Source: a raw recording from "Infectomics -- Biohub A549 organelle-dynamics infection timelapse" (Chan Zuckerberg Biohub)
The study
Live A549 human lung adenocarcinoma cells carrying fluorescent reporters were filmed in 3D on Mantis, a combined label-free and light-sheet fluorescence microscope, under three conditions: uninfected, Dengue virus (MOI 5) and Zika virus (MOI 5), with 81 fields per condition, each condition in one well.

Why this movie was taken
It is one field of the Zika well (B4), part of a systematic collection for comparing cells across conditions over time; it was not chosen for what it shows and may be uneventful. Left panel: fluorescence, green = CAAX-mScarlet (plasma membrane), magenta = H2B-IFP (nucleus). Right panel: label-free phase of the same field, one plane. No channel reports which cells are infected. 11 frames, 120 min apart, from 5 h to 25 h after infection (taking the archive's 'hours post perturbation' as the first frame); 0.260 µm per pixel. Fluorescence is a projection that may not span the cells' whole depth, reduced in size, gamma 0.7, fixed contrast; the brightest parts can saturate. Bleaching, drift and focus are uncorrected. Fields of one well can overlap, so they are not independent replicates.

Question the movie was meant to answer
Do the plasma membrane, the nuclei and the label-free appearance of cells in a Zika-exposed well change between 5 and 25 h after infection, and if so, how and when?

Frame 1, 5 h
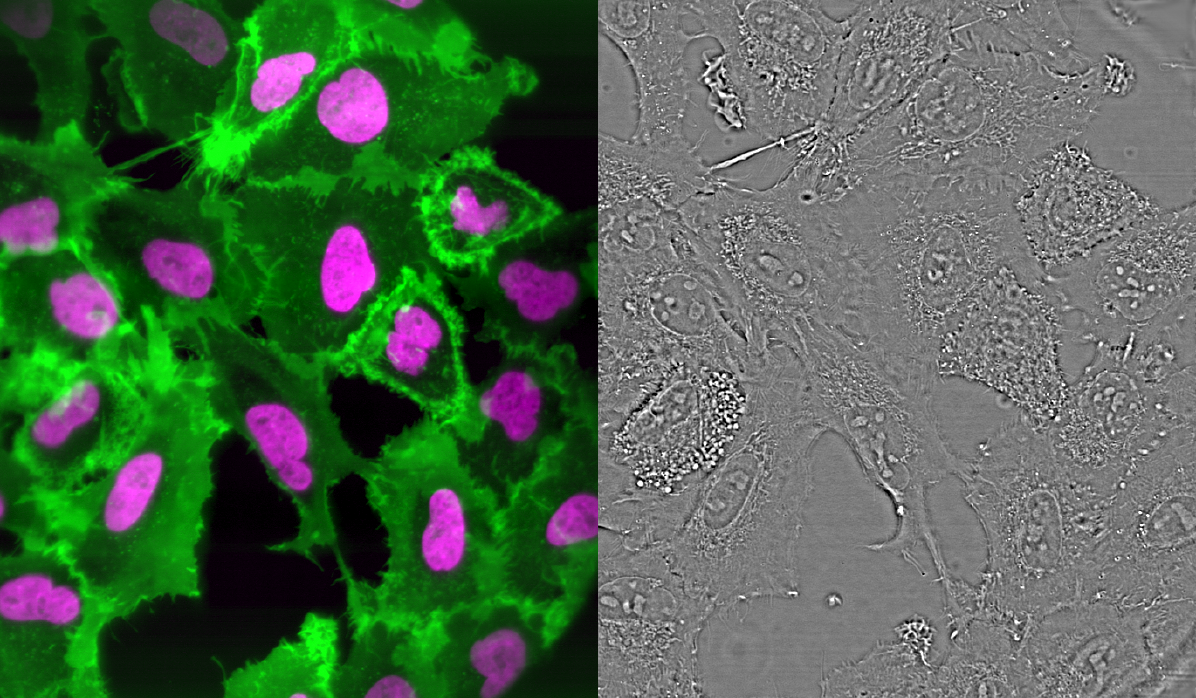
This is a patch of A549 lung epithelial cells, which crawl, divide and form loose contacts as they fill the dish. CAAX-mScarlet is anchored by its lipid tail mainly in the plasma membrane, so it outlines spread area, protrusions and some internal membrane, while H2B-IFP marks chromatin. Phase shows the unlabelled nucleoli, granules and vesicles.

From other work, Zika enters by endocytosis, translates its RNA at the ER and remodels ER membranes into replication sites, with virus release usually building over roughly a day. The movie asks whether that hidden work alters cell shape, nuclei or cytoplasm. At 5 h infection is probably still early, and nothing here identifies infected cells.

Most cells are well attached: they lie flat, with fine spikes along free edges and contacts, around open gaps. Their nuclei are largely oval with clear nucleoli, and none shows mitotic chromosomes. The population is already uneven, though. Two neighbouring cells are compact, with ruffled borders, granular cytoplasm and lobed nuclei, and another has its nucleus ringed by refractile vesicles, possibly lipid droplets or vacuoles. Some nuclei are overlain by CAAX-rich membrane, perhaps endosomal or Golgi. Stress or ordinary A549 variability could explain these differences as well as virus could.

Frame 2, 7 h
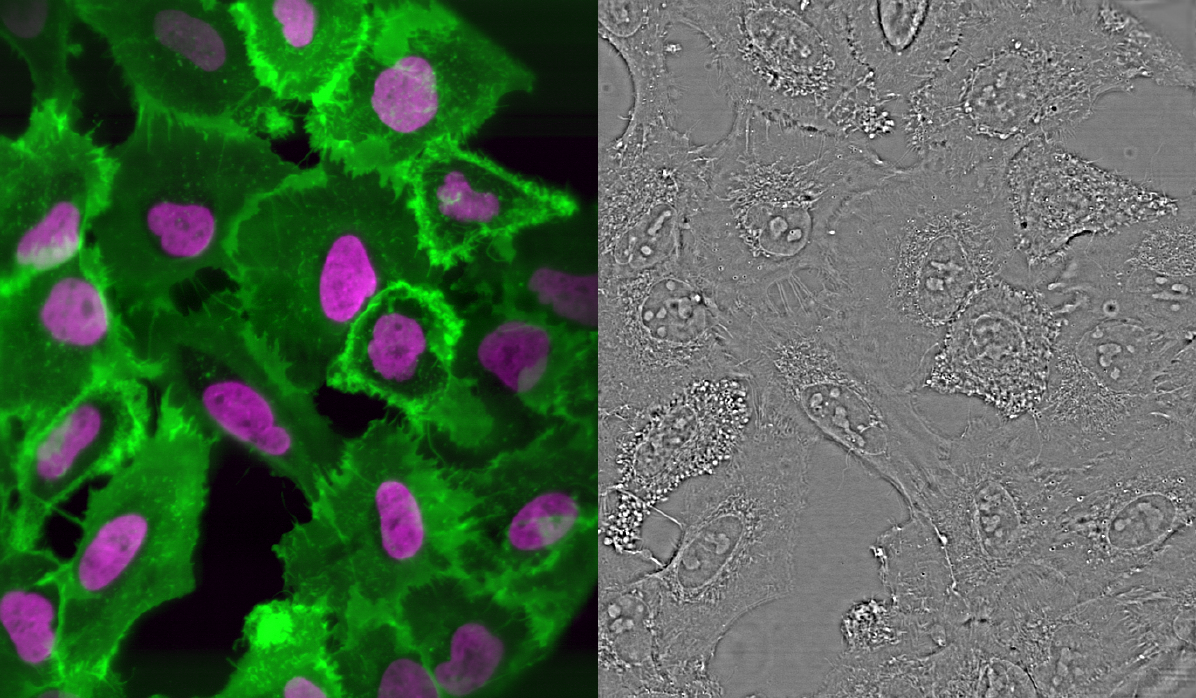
Ordinary crawling and contact remodelling dominate these two hours. Near the gap, the elongated cell withdraws its branched protrusion while its right-hand neighbour pushes a spiky, CAAX-labelled edge into the space. Thin strands span a new opening between the elongated cell and the cell above, probably retraction fibres left where adhesions held as the cell bodies separated. At the upper edge, the bundle of taut membrane processes is gone and the adjoining cells have shifted, consistent with released tension.

The compact cells are not simply deteriorating. One has extended into a point, and the other's lobed nucleus now looks rounder, so that lobing was changeable and weak evidence of lasting nuclear damage. By contrast, the central elongated cell keeps its small nuclear lobe.

The vesicle-rich cell remains refractile and now has a clearer membrane rim and thin tethers to its neighbour, suggesting partial retraction. I see no mitosis or cell death, and nothing attributable specifically to Zika.

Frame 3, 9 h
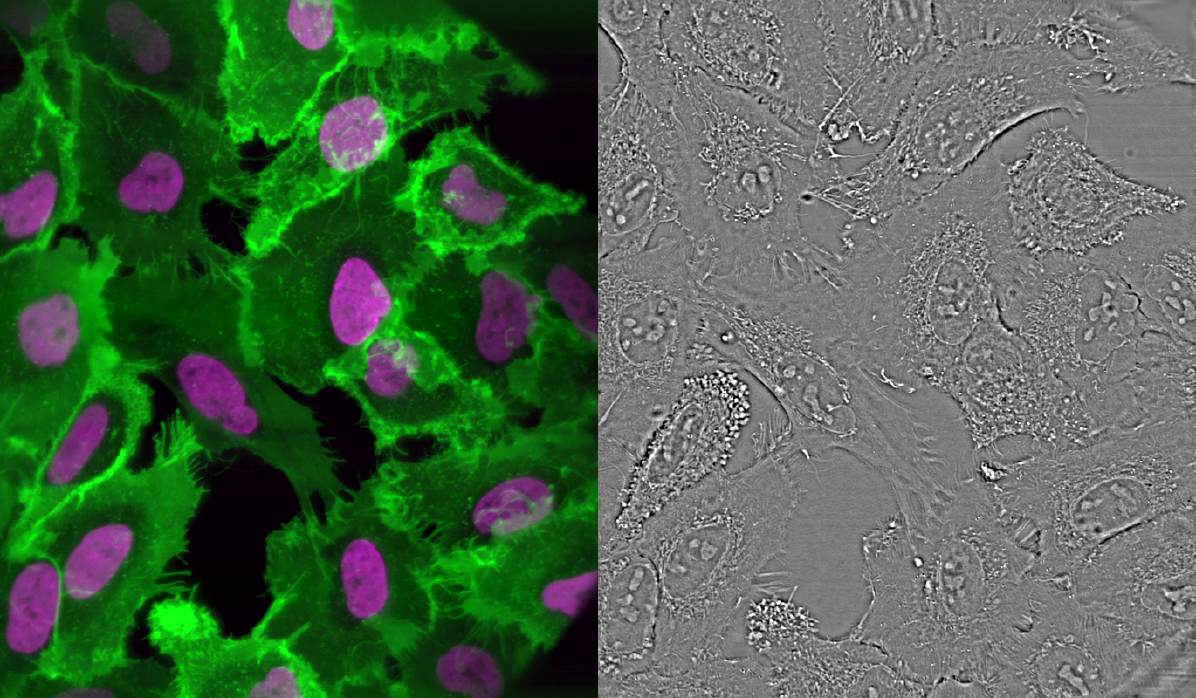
The compact cell at the centre has respread, which argues against it being a dying cell. At 7 h it sat inside a thick, ruffled CAAX rim; now it has extended away from its nucleus, its border is flatter and its granules are more dispersed. A CAAX-rich patch now overlaps the nucleus, probably endosomal or Golgi membrane, or overlying surface folds. Similar patches strengthen over some nuclei and fade over another, so they look more like membrane traffic or cell geometry than a progressive viral effect. The other compact cell has hardly changed.

The elongated cell has broadened its narrow process into a fan-shaped lamella, with phase streaks that could be actin bundles. Its left neighbour is pulling away, leaving long parallel spikes, probably retraction fibres. The cell near the upper edge has stretched, and its nucleus has moved with it.

The vesicle-rich cell remains loaded with refractile bodies. I see no mitosis or death, and Zika's contribution remains undetermined.

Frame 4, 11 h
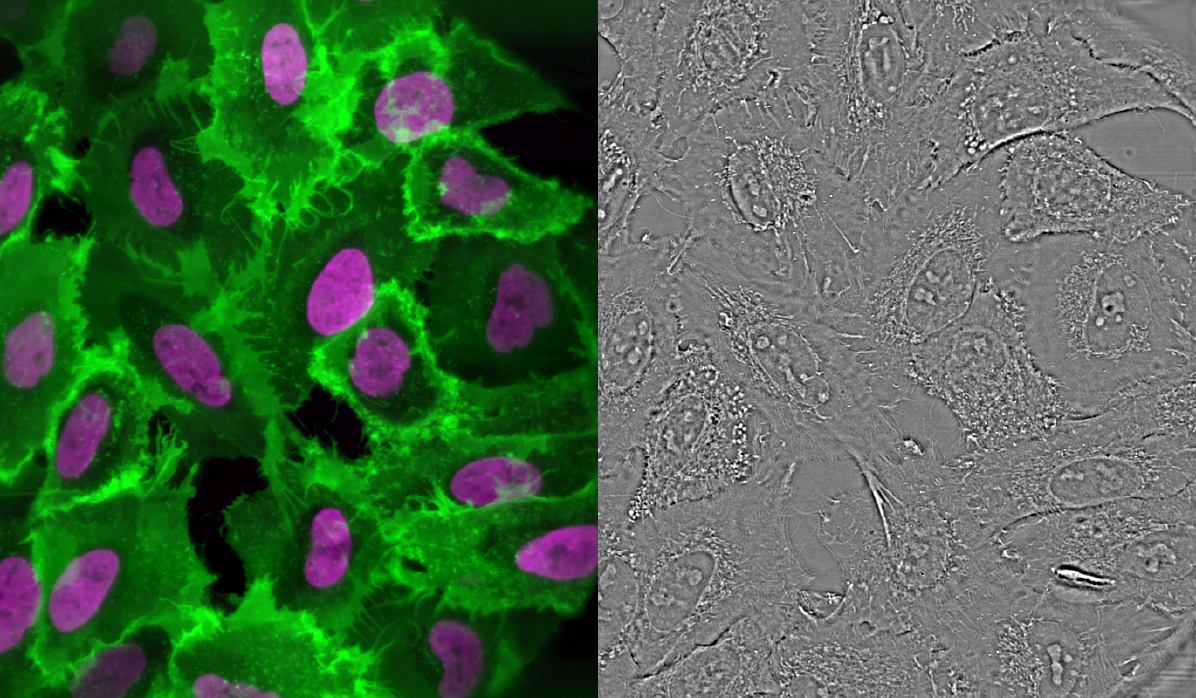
The cells are spreading and closing the open spaces between them, so adhesion and actin-driven protrusion still work at 11 h. The large gap has narrowed as sheets advanced from its borders. The granular, CAAX-bright mound at its lower edge has flattened into a spiky lamella. Beside the elongated cell, a serrated CAAX band now lies where the gap and the cell's fan were, probably neighbouring lamellae overlapping and doubling the membrane signal.

The vesicle-rich cell has also flattened: its refractile bodies, packed around the nucleus at 9 h, are now scattered through a broader cytoplasm. That suggests the earlier crowding partly reflected retraction, and weighs against steady vacuolation. The central compact cell's nucleus looks rounder and has largely lost its overlying CAAX patch, supporting changeable membrane traffic or folding.

One lower nucleus has gained a waist, perhaps from deformation during spreading. The elongated cell keeps its nuclear lobe. I see no mitosis or death, and nothing specific to Zika.

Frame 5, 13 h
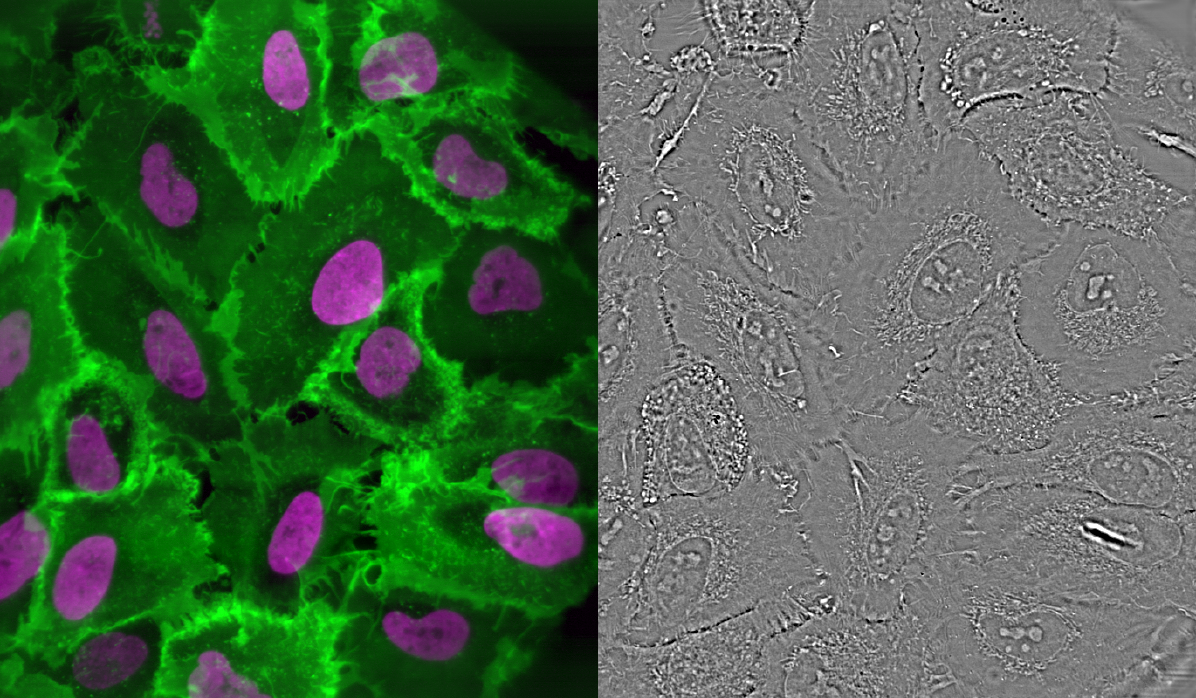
The cells have almost sealed the sheet by 13 h. The large lower gap has closed, leaving small holes along borders where neighbouring membranes have not fully met. The cell with the largest central nucleus now reaches the elongated cell with a broad lamella. Their broad CAAX band has thinned to a scalloped seam, as if the overlap has shrunk. Lower down, an advancing cell meets its neighbour in a CAAX-rich zone of fibres and loops, probably ruffles and retraction fibres.

At the upper edge, a cell has entered mitosis, the first in this movie. It lay flat with a dim interphase nucleus at 11 h; now its body has pulled in behind a steep edge ringed by radial retraction fibres, phase shows no nuclear outline, and its H2B is a narrow column of separate clumps. That fits prometaphase or metaphase chromosomes, although the field cuts the cell off.

The vesicle-rich cell has contracted again, crowding refractile bodies inside a sharp rim. Its repeated spreading and retraction argues against steady vacuolation there, though the vesicle load persists. The waisted nucleus is now a smooth oval, supporting temporary deformation, while an upper-left nucleus has become indented. Nothing identifies a Zika effect.

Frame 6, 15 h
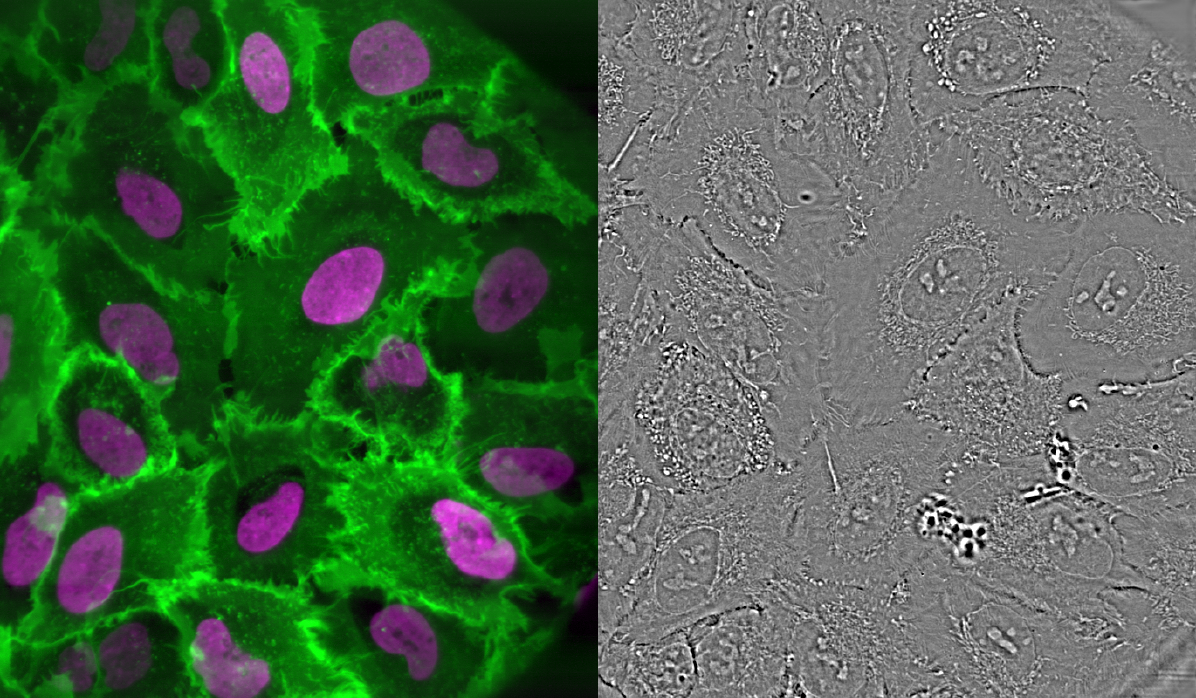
The mitotic cell at the upper edge has divided. Where its chromosome column lay at 13 h, two cells now sit side by side with a CAAX border between them, each holding an elongated, bent nucleus with spread H2B, as dim as in the parent at 11 h. Anaphase and cytokinesis fell between frames, but the pair shows that a cell could complete division well before the end of the day.

The other cells keep rearranging inside a nearly closed sheet. The bright-nucleus cell at lower right has moved leftward, and its nucleus no longer overlaps its neighbour's; straight membrane strands between them are probably retraction fibres. Its opposite contact has exchanged loops for a denser, serrated CAAX edge, consistent with protrusion over or against the adjoining cell.

The central compact cell's nucleus, round at 13 h, is again lobed and displaced toward one side, with CAAX-rich membrane across it. Cytoskeletal forces or pressing membrane could cause this. Meanwhile, two indented nuclei have become smooth ovals, so nuclear deformation still goes both ways.

The vesicle-rich cell has respread with its load intact, and refractile bodies now ring an upper-right nucleus more completely. Refractile clusters over the lower right have no matching CAAX blebs, so they are probably debris. Nothing identifies a Zika effect.

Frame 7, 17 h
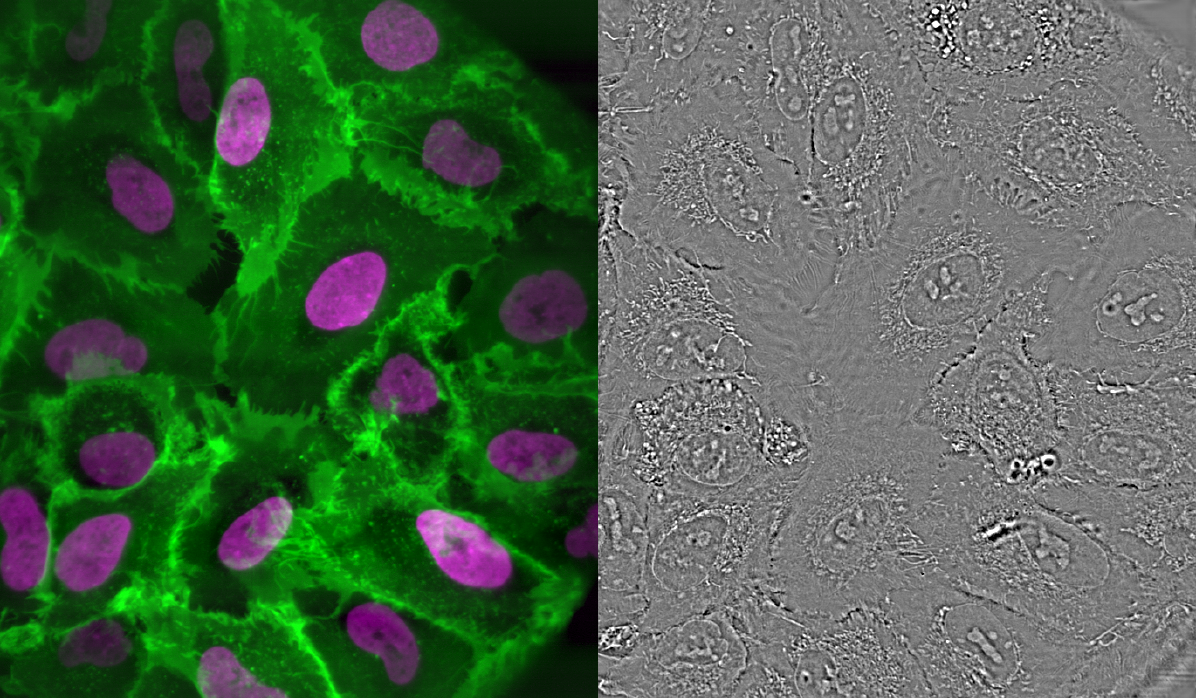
Cells in the nearly closed sheet are crawling over one another's margins. The bright-nucleus cell at lower right keeps advancing leftward: its serrated edge stopped short of its neighbour's nucleus at 15 h, and now CAAX-rich folds or fibres lie across that nucleus. Such overlap can explain some earlier patches over nuclei better than endosomes or Golgi. The nucleus above the vesicle-rich cell also has its CAAX overlay where the two borders meet.

The upper central cell has carried its nucleus downward and widened its lamella; fine strands beyond the tip could be filopodia or retraction fibres. A small gap has reopened beside it, so closure is reversible.

The vesicle-rich cell has shortened, and its refractile bodies have split into clusters. In the upper-right cell these bodies have instead built up: sparse at 5 to 7 h and a single cluster at 11 h, they are now larger and crowd both sides of the nucleus. Stored lipid or swollen endosomes or lysosomes could look like this. The central compact cell's nucleus has rounded again, with less membrane over it. The refractile clusters over the lower right shifted independently of the cells, supporting debris.

I see no mitosis or death, and nothing specific to Zika.

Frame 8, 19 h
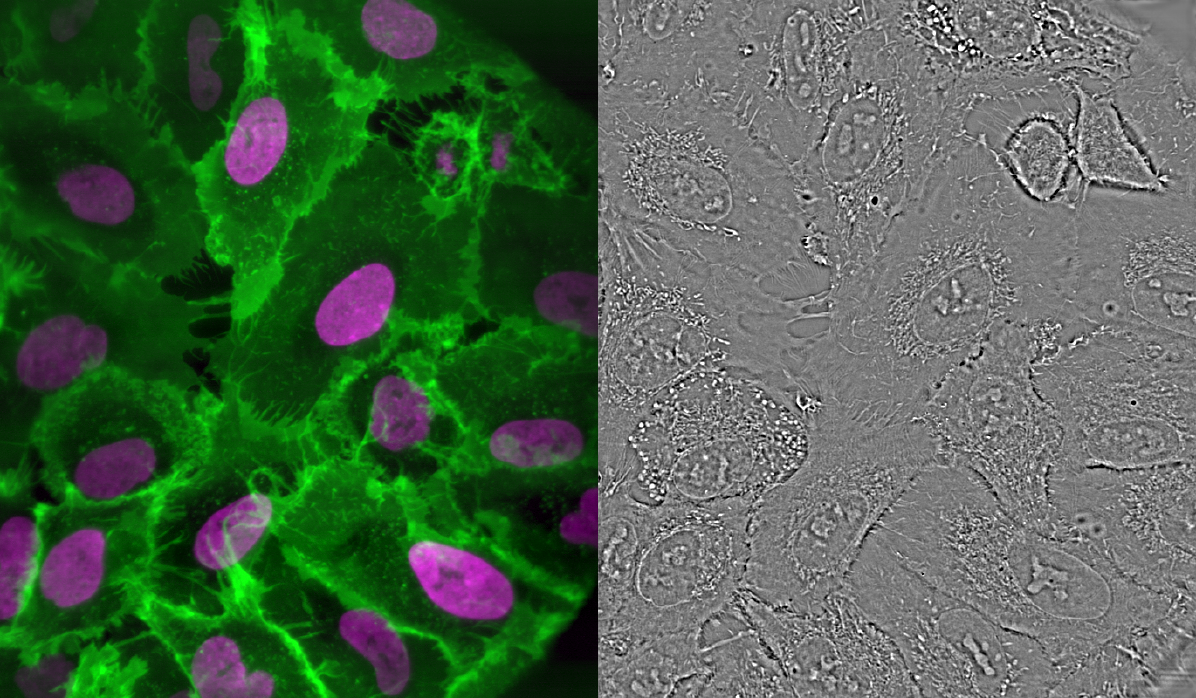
A cell at upper right has divided. At 17 h it was flat, with one indented interphase nucleus; by 19 h two small, sharply bordered cells touch at a narrow point, each holding a compact H2B mass. The matched pair fits daughters in late telophase or very early G1, with chromatin still condensed, better than death by fragmentation. Rounding and chromosome separation fell between frames. The CAAX-labelled spikes across the newly exposed space are probably retraction fibres left by rounding, which could guide respreading. The mother was one of the two compact, granular cells of the first hours, so that look did not mark a failing cell. Its infection status is unknown.

Elsewhere, the gap beside the upper central cell has widened, bridged by membrane strands. The vesicle-rich cell has respread, its refractile bodies dispersed again. The nucleus above it has lost its CAAX overlay, supporting temporary border overlap. At lower right, strands now converge across the neighbour's nucleus, while the refractile clusters have gone without visible injury beneath, as expected for loose debris.

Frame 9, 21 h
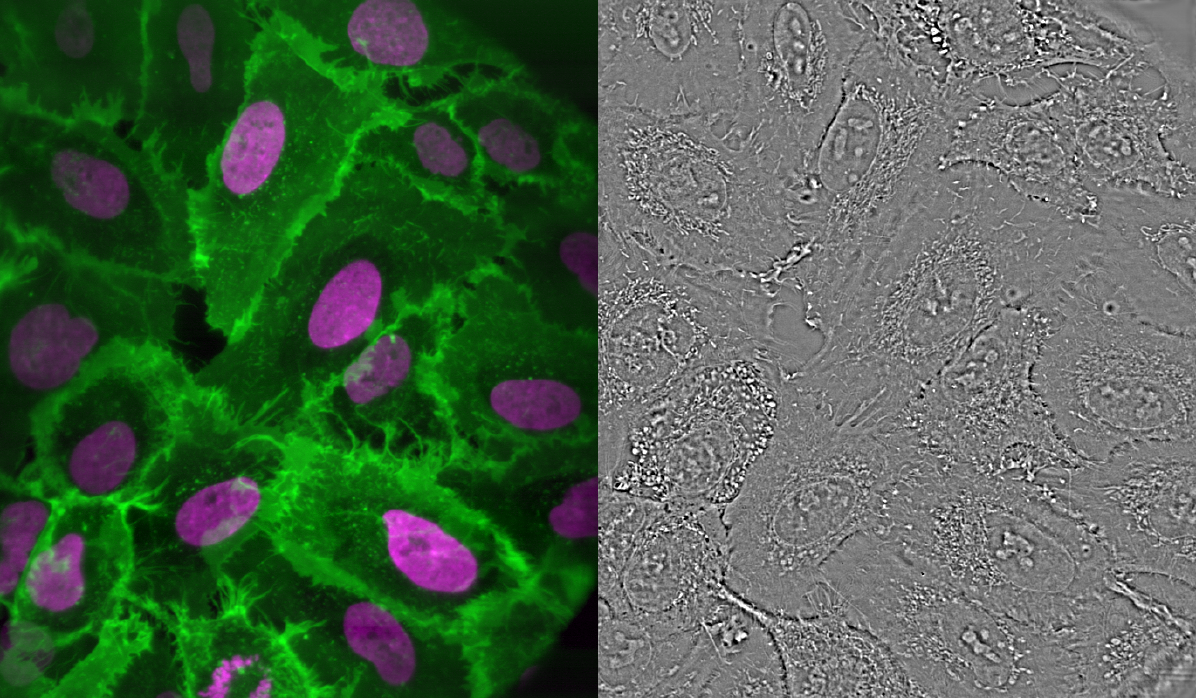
The upper-right daughters have re-entered interphase, confirming the division. By 21 h both have flattened beside each other, with oval nuclei, diffuse H2B and visible nucleoli, so chromatin decondensation and cell respreading worked late in the movie.

Another cell, at the lower edge, probably now enters mitosis. Its H2B, a lobed interphase nucleus at 19 h, has become bright, clumped and partly ring-like; phase no longer shows a clear nuclear outline, and CAAX-rich spikes fan from its border. That fits a prometaphase chromosome ring with retraction fibres, but the field cuts it off and apoptotic condensation remains possible.

The strands that converged over the bright-nucleus cell's neighbour have given way to smooth patches at that nucleus's edges, consistent with shifting membrane overlap. The central compact cell's nucleus has moved against its large neighbour, with CAAX folds where they meet. The vesicle-rich cell has contracted again, crowding its refractile bodies. None of this identifies a Zika effect.

